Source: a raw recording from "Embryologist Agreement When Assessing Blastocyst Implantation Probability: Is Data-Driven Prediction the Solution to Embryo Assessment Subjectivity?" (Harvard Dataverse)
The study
Embryologists and a computer model graded videos of human IVF embryos for implantation probability, and three embryologists also gave morphological scores. There are no treatment or control groups. This embryo's grades and outcome are not given.

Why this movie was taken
It is one recording of the collection, made so that embryo assessments could be compared; it was not chosen for what it shows and may be uneventful. One living human embryo lies in a round culture microwell of a time-lapse incubator (EmbryoScope-type, inferred). Grey is label-free transmitted light at a single focal plane, so parts outside that plane are blurred or missed; there is no fluorescent marker. The large ring is the well wall. 472 frames, about 15 min apart (slightly uneven), run from 0.6 to 118.4 h on the instrument's clock (zero not stated; inferred: insemination); frame 100 = 25.3 h, 200 = 50.4 h, 300 = 75.4 h, 400 = 100.4 h. No stimulus is recorded; insemination method and culture conditions are unknown. Pixel size is unknown. Compressed video, shrunk to 360 px, corner labels blanked, fixed contrast, no registration; abrupt whole-field changes of position, focus or brightness are probably from the instrument or dish handling.

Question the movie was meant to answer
What does this embryo do over about five days in culture, when does its appearance change, and what could an observer use to grade it?

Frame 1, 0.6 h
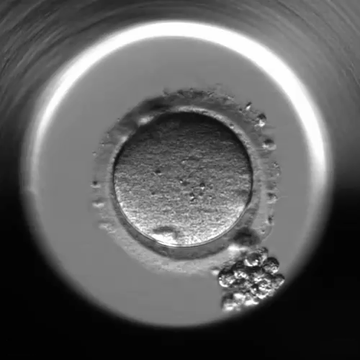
This is a single human egg, probably just inseminated, at the start of a program it must run largely on stored maternal supplies. The cell fills most of the zona pellucida, the glycoprotein shell that binds sperm and later holds the blastomeres together. Only a narrow perivitelline space separates the two. A clump of rounded cumulus cells and scattered corona remnants still cling to the outside of the zona; in the ovary such cells feed the oocyte through processes crossing the shell. An egg this bare so soon after the clock's start suggests it was stripped for sperm injection, but that is a guess.

In other human embryos, fertilisation completes meiosis II with release of a second polar body, pronuclei then form and vanish, and cleavages follow through days 2 and 3. Major activation of the embryo's genome comes around the 4- to 8-cell stage, then compaction and a blastocyst. The recording will show which steps this embryo reaches, when, and how evenly, which is what graders use.

For now the cytoplasm is one undivided, finely granular mass with a few small inclusions. No pronuclei are visible and no polar body is clearly resolved in this plane, so fertilisation is not yet demonstrated.

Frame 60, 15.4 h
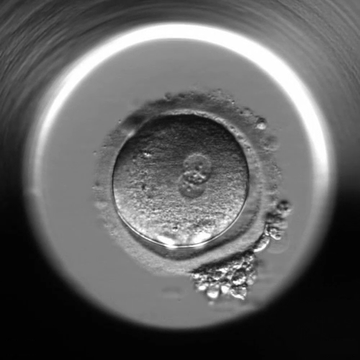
The egg has been fertilised: it has become a zygote with two pronuclei, normally one maternal and one paternal, each a haploid set of chromosomes in its own envelope. They are faint at about 5 h, already paired and distinct by 7 to 8 h, then enlarge, probably through nuclear import and chromatin decondensation. The pair forms close to the egg's centre, shifts outward to a little under half the egg's radius by 7 to 9 h, then drifts back by 15.4 h, never reaching the cortex; in other zygotes, microtubules and dynein move pronuclei. Nucleolar precursor bodies now cluster where the pronuclei meet, a polarisation graders can score. DNA replication is probably under way but cannot be seen here.

A second bright body joined the earlier marginal patch by 3.1 h, consistent with second polar body release; that first patch may have been an out-of-focus first polar body. The perivitelline space widened slightly early as the egg drew in.

Outside, cumulus cells have spread along the zona, which flattens beneath them, so they are probably alive and adhering.

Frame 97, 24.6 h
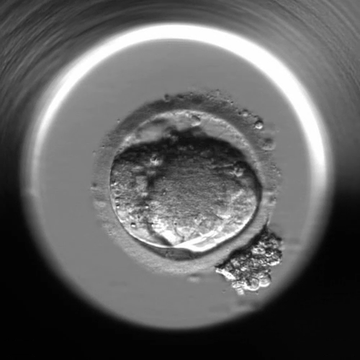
The zygote has passed through its first mitosis and cleaved, quickly, into what look like two cells of similar size. Up to 18.4 h the pronuclei stay pressed together with their nucleolar precursors gathered at the contact. At 20.1 h both are still present, but by 21.6 h the precursors have gone and only a faint pronuclear outline remains, so the envelopes are breaking down, probably under rising CDK1-cyclin B. By 22 to 23 h the cytoplasm looks uniform, while an unseen spindle probably aligns and separates the parental chromosomes.

Cytokinesis is caught between two frames: the egg is single and only slightly elongated at 23.9 h, and at 24.1 h two rounded outlines overlap, with a notch at each end of the cleft. An actomyosin ring probably drew in the cortex. Within half an hour the sisters turn so that one lies largely over the other, and by 24.6 h their surfaces are ragged and blebbed, with small bodies in the widened perivitelline space, suggesting cortical ruffling or fragmentation. A hidden third cell is not excluded.

At 20.1 h the egg pulls away from part of the zona, exposing marginal bodies that strengthen the polar-body reading. The cumulus cells draw into a compact clump that shifts along the zona, consistent with active contraction or migration.

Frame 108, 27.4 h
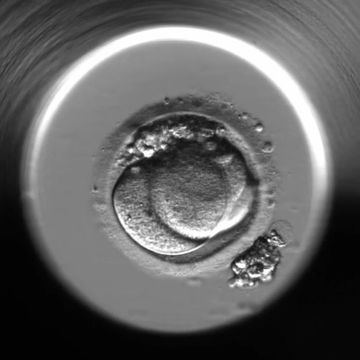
The embryo has completed its first visible cleavage and is settling at a probable two-cell stage, with substantial fragmentation. By 25.1 h the ragged surface of division has given way to smoother, rounded margins, as expected when the cortex relaxes after mitosis. The blastomeres first lie almost stacked, then slide apart, so that by 27.4 h two large outlines of broadly similar width cross, and the central "disc" is probably their overlap. A hidden third cell is not excluded. No nuclei are resolved, so neither the chromosome split nor a single nucleus per cell can be confirmed.

Between 24.6 and 26.1 h the small bodies gather into a clump on one side of the perivitelline space, and the blastomeres then press up against it. They are probably cytoplasm pinched off by an unstable cortex during cytokinesis. Such loss costs the daughters maternal stores and lowers morphological grade, though fragments can sometimes be reabsorbed.

Outside, the cumulus clump contracts and withdraws from the zona, with a thin-walled bleb at its edge, so its health is now less certain.

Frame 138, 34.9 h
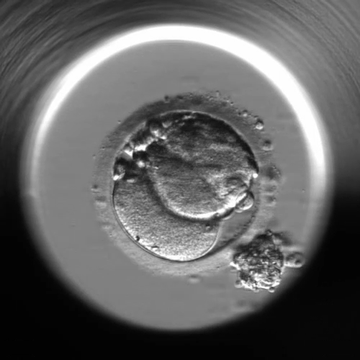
The embryo remains at the probable two-cell stage, with no new cleavage furrow in about 7.5 h. The blastomeres are probably replicating DNA and preparing for the next mitosis; in other human embryos this second cycle often lasts around 10 to 12 h. No nucleus is clearly resolved, so the cycle phase is inferred.

The blastomeres keep repacking inside the zona. One spreads into the space held by fragments while the other settles against the opposite wall, and their overlap shrinks. At 33.6 h the lower cell's edge can be followed across its neighbour, supporting the overlap reading and two cells of fairly similar size.

The advancing blastomere squeezes the fragment band into a smaller group at one side, while a rounded body is carried along its free margin between 28.6 and 31.1 h. Streaks over this cell from 31.1 h may be surface folds or flattened fragments, so the reduced clump does not prove reabsorption.

The cumulus clump stays compact, but its changing edge blebs suggest active or stressed cells.

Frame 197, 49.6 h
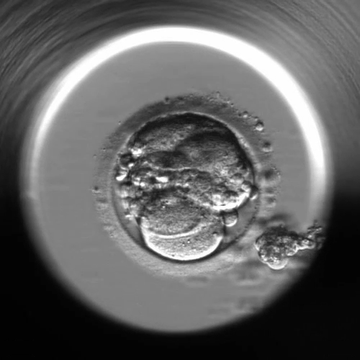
The embryo has gone through its second round of cleavage, and it is now probably at a heavily fragmented four-cell stage. The two sisters divide about an hour apart. The blastomere that had spread over its neighbour stretches at 36.1 h and is split by a furrow at 36.4 h; the other then draws off the zona with a ruffled, contracting surface and shows two outlines between about 37.4 and 38.1 h. By 39.9 h the surfaces have rounded into a pair of overlapping outlines at each end. This puts about 12 to 14 h between cleavages, close to the usual pace, with near-synchronous sisters, though overlap hides exactly which outline belongs to which cell.

The following 10 h bring mainly repacking, probably during DNA replication and early embryonic genome activation, neither of which is visible. Fragments now fill a broad band between the cell pairs, so the shrunken clump at 34.9 h was not lasting reabsorption. This band may limit blastomere contact needed later for compaction. By 49.6 h the blastomeres beside it spread back toward the zona; overlap leaves the exact cell count uncertain.

Outside, the cumulus clump elongates away from the zona.

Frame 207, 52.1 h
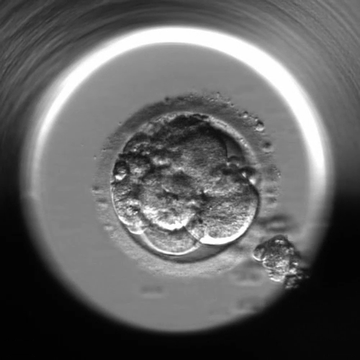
The embryo has probably begun its third round of cleavage, about 13 h after the second, and is passing beyond four cells. The first sign is fast: by 50.1 h a smooth, rounded lobe bulges into the perivitelline space on the side nearest the cumulus clump, with a notch and small fragments between it and the upper blastomere. This is consistent with one cell cleaving, though a blastomere swinging out from behind its neighbours could look similar.

A second change follows by 50.9 h, when a new cleft separates outlines in the lower half. The cells keep shifting through 51.6 h, and by 52.1 h a ruffled central cell lies beside a rounded one. Staggered changes suggest asynchronous divisions, with perhaps five to seven cells now; overlap prevents a firm count.

The moving blastomeres displace much of the fragment band toward one side, bringing the formerly separated cell groups closer. That may restore contacts useful for compaction, but the fragments themselves remain.

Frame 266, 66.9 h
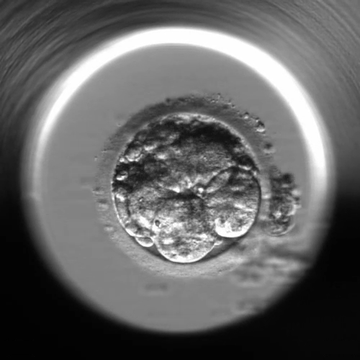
The embryo finishes much of its third cleavage round early, then spends about 10 to 12 h tightening its packing, probably at about six to eight cells. The decisive change is immediate: by 52.4 h a deep cleft splits the upper mass into two rounded blastomeres, and the others also bulge separately, supporting asynchronous divisions spread over roughly two and a half hours. The cleft stays open until about 55 h, then closes as the two cells press together.

From about 56 to 57 h the blastomeres flatten against one another. By 66.9 h several borders converge near the centre and the upper outlines blur, while the two cells nearest the remaining perivitelline gap keep clear, convex edges. Growing E-cadherin contacts and cortical tension could explain this as early adhesion, but it is not yet compaction; overlap or focus could also hide borders. No further cleavage is certain, and the embryonic genome is probably becoming more active, unseen.

Fragments persist along the zona, mostly outside the main contacts. The cytoplasm looks coarser, with small round inclusions that could be vesicles or overlying fragments.

Outside, the cumulus clump changes shape and shifts along the zona, consistent with migration.

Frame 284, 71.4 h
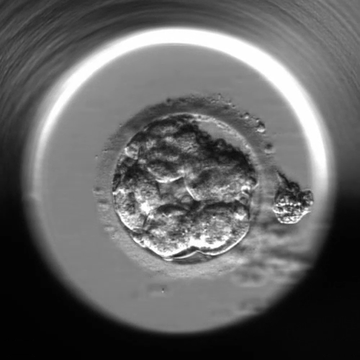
The embryo has probably entered its fourth cleavage round, passing beyond about eight cells some 16 to 18 h after the third began. At 67.6 h the two blastomeres nearest the perivitelline gap are still broad and smooth. By 68.4 h the one beside the cumulus clump shows two overlapping outlines and its neighbour's margin has become ragged, as expected of contracting mitotic cortex. Smaller rounded outlines crowd this half at 69.9 and 70.6 h, supporting staggered divisions, though repacking could mimic some and overlap prevents a count.

These divisions loosen the flattened packing of 66.9 h, so that adhesion was not stable compaction. Mitotic cells usually round up and weaken their contacts; by 71.4 h a pocket separates several cells centrally. The fragment-covered side also pulls off the zona, opening a new gap, probably through contraction or shifting of the cells beneath. Fragments remain abundant.

The cumulus clump contracts into a blebbed, granular knot with a tapered strand toward the zona, suggesting a retracting attachment, perhaps under stress.

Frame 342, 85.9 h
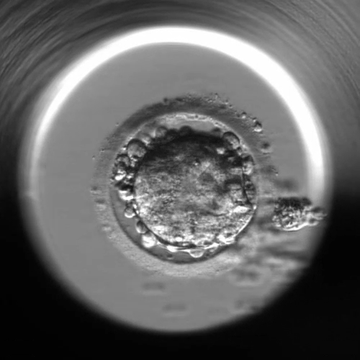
The embryo has compacted into a morula. Until 76.1 h it is still loose, with small rounded blastomeres crowding the side toward the cumulus clump, probably finishing the fourth cleavage round. Their borders begin to blur by 78.6 h and the mass draws off the zona. One long cleft remains at 83.4 h, and by 85.9 h a smooth, nearly circular outline encloses most of the cells.

In other human embryos, rising actomyosin tension at the outer surfaces, with E-cadherin holding the contacts, pulls blastomeres together like this. It also prepares outer and inner cells for trophectoderm and inner cell mass fates, which cannot be seen here.

The fragments are left as a beaded ring in the widened perivitelline space, probably because they cannot contract or adhere like whole cells. They therefore did not prevent compaction, as I had feared at 49.6 h. Some larger bodies beside the cumulus-facing edge could be excluded blastomeres, so compaction may be incomplete.

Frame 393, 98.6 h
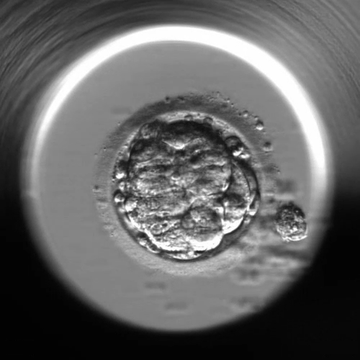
The morula has loosened and recompacted, and may now be starting to cavitate. The smooth mass of 85.9 h begins to open within an hour: by 86.9 h a furrow cuts off a cell on the cumulus-facing side, by 87.6 to 88.1 h the furrow gapes beside rounded lobes, and by 90.1 h lobes stand out around most of the edge. Mitotic rounding in a fifth cleavage round would do this, but so would a fall in tension without division; no daughter cells can be followed. In one set of human morulae about 60% loosened and recompacted at least once, and only about 28% of those did so together with further division (PMC9883889). My earlier compaction was therefore real but temporary.

By 92.1 h the cells have pulled together again into a broader mass filling more of the zona, with fewer separate bodies outside, so some excluded cells may have rejoined. It stays compact through 94.4 h.

From 96.6 h the cumulus-facing margin remodels, and by 98.6 h cell borders reappear beside a smooth pocket bounded by a thin curved edge. In other embryos, outer cells seal with tight junctions and pump sodium inward, drawing in water; this pocket could be such early fluid, or just a flattened cell. No established blastocoel is visible.

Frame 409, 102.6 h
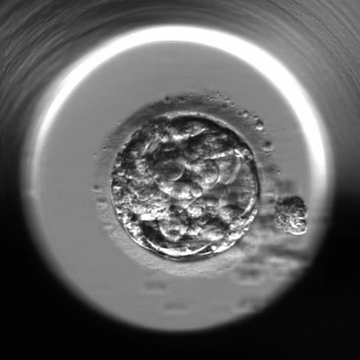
The embryo is cavitating and is now probably an early blastocyst. The pocket at the cumulus-facing side, uncertain at 98.6 h, persists and widens: by 100.6 h it is a smooth, clear crescent between the inner cells and a thin, stretched outer rim. That favours fluid over my alternative of a flattened cell. The outer cells are probably acting as trophectoderm, with Na/K-ATPase drawing water in behind tight junctions. Bands crossing the pocket may be cells or junctions seen through it.

Cells are probably still dividing too. Two large cells opposite the upper pole, with a straight shared border from 99.4 to 100.6 h, give way to several smaller rounded ones by 101.9 h.

By 102.6 h the embryo fills nearly the whole zona, squeezing the fragments into a granular layer along its wall. Smooth, round outlines now appear across the centre, perhaps cells bordering a spreading cavity or several small ones. No distinct inner cell mass can be graded yet.

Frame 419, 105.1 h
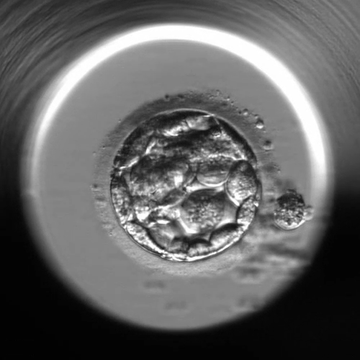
The embryo is now more convincingly an early blastocyst, after a brief setback: at 102.9 h the rim on the cumulus side draws in from the zona and the pocket behind it narrows, leaving a gap in which small bodies lie. The rim then moves back out and meets the zona again by about 104.6 to 104.9 h. Fluid leaking through a junction, or a contraction around dividing cells, could do this; it is far smaller than the halving of volume some clinics call collapse (PMC6993169).

During the recovery, at 103.1 to 103.4 h, small rounded cells crowd the cumulus-facing lower side, probably dividing or repacking. By 104.4 h clear spaces open among them, and at 105.1 h they form a bright-edged cavity lined by plump, bulging cells. The change looks sharpest after 104.6 h, although a small focus shift could exaggerate it.

The rim cells are probably trophectoderm, still few and thick because little pressure has stretched them. The granular, many-sided cell in the middle, drawn into points at its corners, is probably one seen face-on, held by its junctions; an inner cell is also possible.

An oval cell now occupies much of the smooth pocket, so part of what I called fluid at 102.6 h may have been a broad, flattened cell. The embryo ends barely wider, and its upper cells form no distinct inner cell mass.

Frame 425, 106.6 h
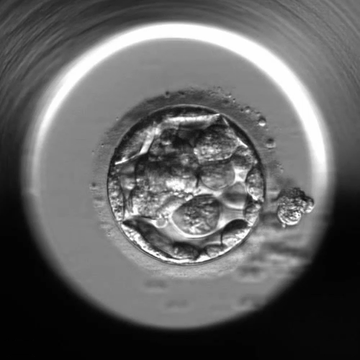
The early blastocyst has begun to expand: fluid is probably entering faster than it leaks out, and the embryo widens by about 4 to 5% in 1.5 h, roughly 14% in volume if spherical. It presses the zona outward as it does so. The rim cells on the lower side flatten from plump bulges into longer lenses, as expected of trophectoderm under rising pressure, while straight, taut edges near the upper pole suggest tension along cells or junctions.

The oval cell in the cumulus-facing pocket lengthens by 105.6 h and is replaced by 105.9 h by smaller outlines with clear gaps between them. Mitosis fits this speed, though shape change or movement out of focus could look alike.

The many-sided cell rounds into a smooth oval as clear space widens around it, weakening my reading of a face-on trophectoderm cell; it may be an inner cell losing contacts. A granular cell mass fills the side away from the cumulus clump, but is too loose to call an inner cell mass.

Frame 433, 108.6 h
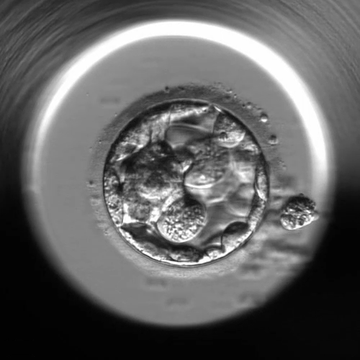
The blastocyst keeps expanding as fluid gathers toward the cumulus side and the inner cells draw together on the other. Its diameter grows by another 4 to 5% in 2 h, consistent with continued trophectoderm pumping behind junctions that hold. The straight, taut edges near the upper pole give way between 107.6 and 108.4 h to a clear space with thin, curved boundaries, probably as fluid spreads there and peels cells apart.

The oval cell moves against the granular mass, reaching it by about 107.9 h, then rounds up and turns coarsely granular. It is therefore probably an inner cell held by remaining contacts, though its texture could also mean mitosis or stress, and focus may exaggerate it. The mass gains a sharper cavity-facing edge, strengthening its case as a forming inner cell mass, but it is still lobed and loose.

Beside the upper pole, a large granular cell is replaced by 107.6 h by a smaller one against the rim; division or repacking could explain this.

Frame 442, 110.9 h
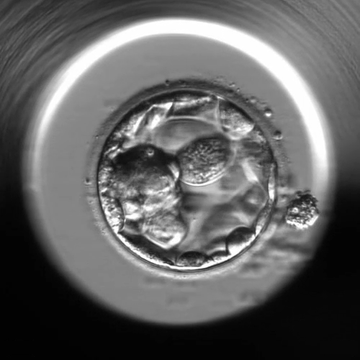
The blastocyst is expanding faster while its inner cells gather into a tighter mass. Its diameter grows by about 8% in 2.3 h, roughly a quarter more volume if spherical, so fluid transport is probably well ahead of leakage. The zona seems to thin as it is stretched, and the rim cells flatten on the lower side, though a few still bulge inward.

The round, coarsely granular cell keeps joining the mass. It draws closer from 109.4 h, becomes streaked by 110.1 h, and by 110.6 h is a smaller, less granular lobe within its contour. Adhesion and spreading over neighbours could do this; a division is possible but unresolved. The return to smoother texture argues against irreversible damage. The mass now has a continuous cavity-facing edge, making a forming inner cell mass more convincing, though it is still lobed.

A second granular cell sharpens into an oval from 109.4 h, touching the mass at a narrow contact. It may be a late-joining inner cell, or a trophectoderm cell seen in projection.

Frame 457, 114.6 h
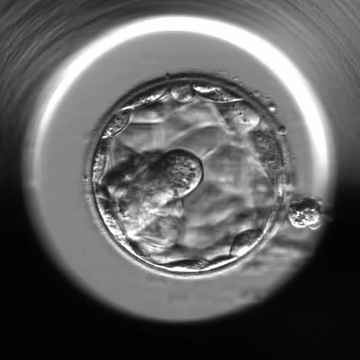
The blastocyst is now clearly expanding, and a straggling cell has joined its forming inner cell mass. Diameter grows by about 8% in 3.7 h, roughly a quarter more volume if spherical, with no collapse seen, so the trophectoderm seal is probably holding. The zona thins further. Along the upper side the rim cells stretch into thin lenses as fluid opens beneath them, and faint polygonal outlines across the cavity are probably trophectoderm borders seen face-on.

The second granular cell is drawn into a point toward the upper rim, so it was probably held at both ends. Its contact with the mass broadens by 113.4 h while the rim-side point is still there; the point shrinks to a small tip by 114.1 h as the cell rounds, and from 114.4 h only a fine strand is left. By 114.6 h the cell caps the mass, trailing that strand. Adhesion to the mass probably outcompeted its broad rim contact and drew the last of it out into a tether, supporting a late-joining inner cell.

The lower lobe rounds, then flattens and streaks after 113.4 h, perhaps spreading over neighbours. The inner cell mass is gradable but still irregular, and several rim cells still bulge.

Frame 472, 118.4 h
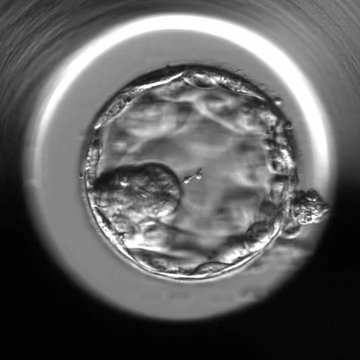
The blastocyst ends the recording well expanded, with an inner cell mass tightened into one compact mound on the wall away from the cumulus clump. The late-joining cell still bulges from the mass, with a notch below it, through 117.1 h. By 117.6 h the notch is filling, and by 118.4 h a single smooth contour covers both, probably through cadherin adhesion and cortical tension.

The fine strand from that cell beads from about 115.4 h and lengthens to 116.9 h, when its beads reach more than halfway to the rim. The beads then move steadily back toward the mass while a faint line still runs on to the rim until about 117.9 h; by 118.1 h that line is gone and a stub remains. It is therefore probably a cytoplasmic string that was drawn in or carried its beads inward before it parted. In other human blastocysts, such strings link inner cell mass and trophectoderm, and vesicle-like bodies move along them both ways (PMC10366360).

Diameter grows about 7 to 8% more without collapse, and many rim cells flatten. On the cumulus side a granular rim cell gives way to smaller outlines after 117.1 h, suggesting division. A rounded body appears outside the zona beside the cumulus clump in the last frame, perhaps a cumulus bleb; one frame cannot show that hatching has begun. A grader could weigh this good expansion and cohesive inner cell mass against uneven trophectoderm and heavy early fragmentation.

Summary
A fertilised human egg divides on maternal stores, activates its own genome, then uses adhesion, contractility and fluid transport to build a blastocyst; only the shape changes are visible here. Paired pronuclei were distinct by 8.1 h and had dissolved by 22 to 23 h. The first cleavage came between 23.9 and 24.1 h and was followed by heavy fragmentation; the second ran from 36.4 to about 38 h, and a staggered third from about 50 to 52.4 h. The blastomeres flattened together by 66.9 h, then loosened as a probable fourth round began at about 68 h. A smooth morula formed by 85.9 h, opened into lobes at 87 to 90 h and recompacted by 92.1 h. A possible fluid pocket appeared at 98.6 h, the rim briefly drew in at 102.9 h, and a convincing cavity was present by 105.1 h. From 106.6 to 118.4 h the blastocyst widened by about a third, more than doubling in volume if spherical, probably through sodium and water transport behind a sealed trophectoderm. Inner cells meanwhile gathered into one compact mass.

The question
The movie answers clearly what this embryo does: it develops from fertilised egg to expanded blastocyst in under five days, with no hatching established. Its appearance changes most at pronuclear loss (20.1 to 22 h), at cleavage (24.1, 36.4 and about 50 h), at compaction (85.9 h), and during cavitation and expansion (98.6 to 118.4 h). A grader could use these timings, the near-synchronous second cleavage, the fragmentation at 34.9 h, the fragments left outside at 85.9 h, the brief loosening of the morula, and the expansion, cohesive inner cell mass and uneven trophectoderm at 118.4 h. It answers grading only partly: overlap hides cell counts, symmetry and nuclei in one plane, and neither chromosomes nor implantation are shown.

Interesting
1. Fragments ringed the morula at 85.9 h and were pressed against the zona by 102.6 h; few are distinct at 118.4 h. Living cells may engulf them, or the expanding trophectoderm may flatten and hide them. Their exclusion is fairly sure, their fate unknown; a heavily fragmented embryo that pushed its fragments aside has led to a live birth (PMC6077517). Membrane labelling with three-dimensional imaging in donated embryos could follow them.

2. Compaction reversed at 87 to 90 h and returned by 92.1 h. Mitotic rounding may have weakened contacts, or tension may have fallen without division. The reversal is fairly sure, the cause is not; such loosening is common, and only about 28% of the embryos showing it did so with further division (PMC9883889). Live chromatin and actin markers would separate these, and a set of embryos with known outcomes could show whether it matters.

3. A late-joining inner cell trailed a beaded strand toward the opposite rim, longest at 116.9 h. Its beads moved back toward the mass before the link to the rim was lost at about 118 h. It may be a passive tether being drawn in, or a transport link like the strings that carry vesicle-like bodies in other human blastocysts (PMC10366360). Its existence is fairly sure, its role a guess. Membrane and vesicle labels, or laser cutting, could test it.

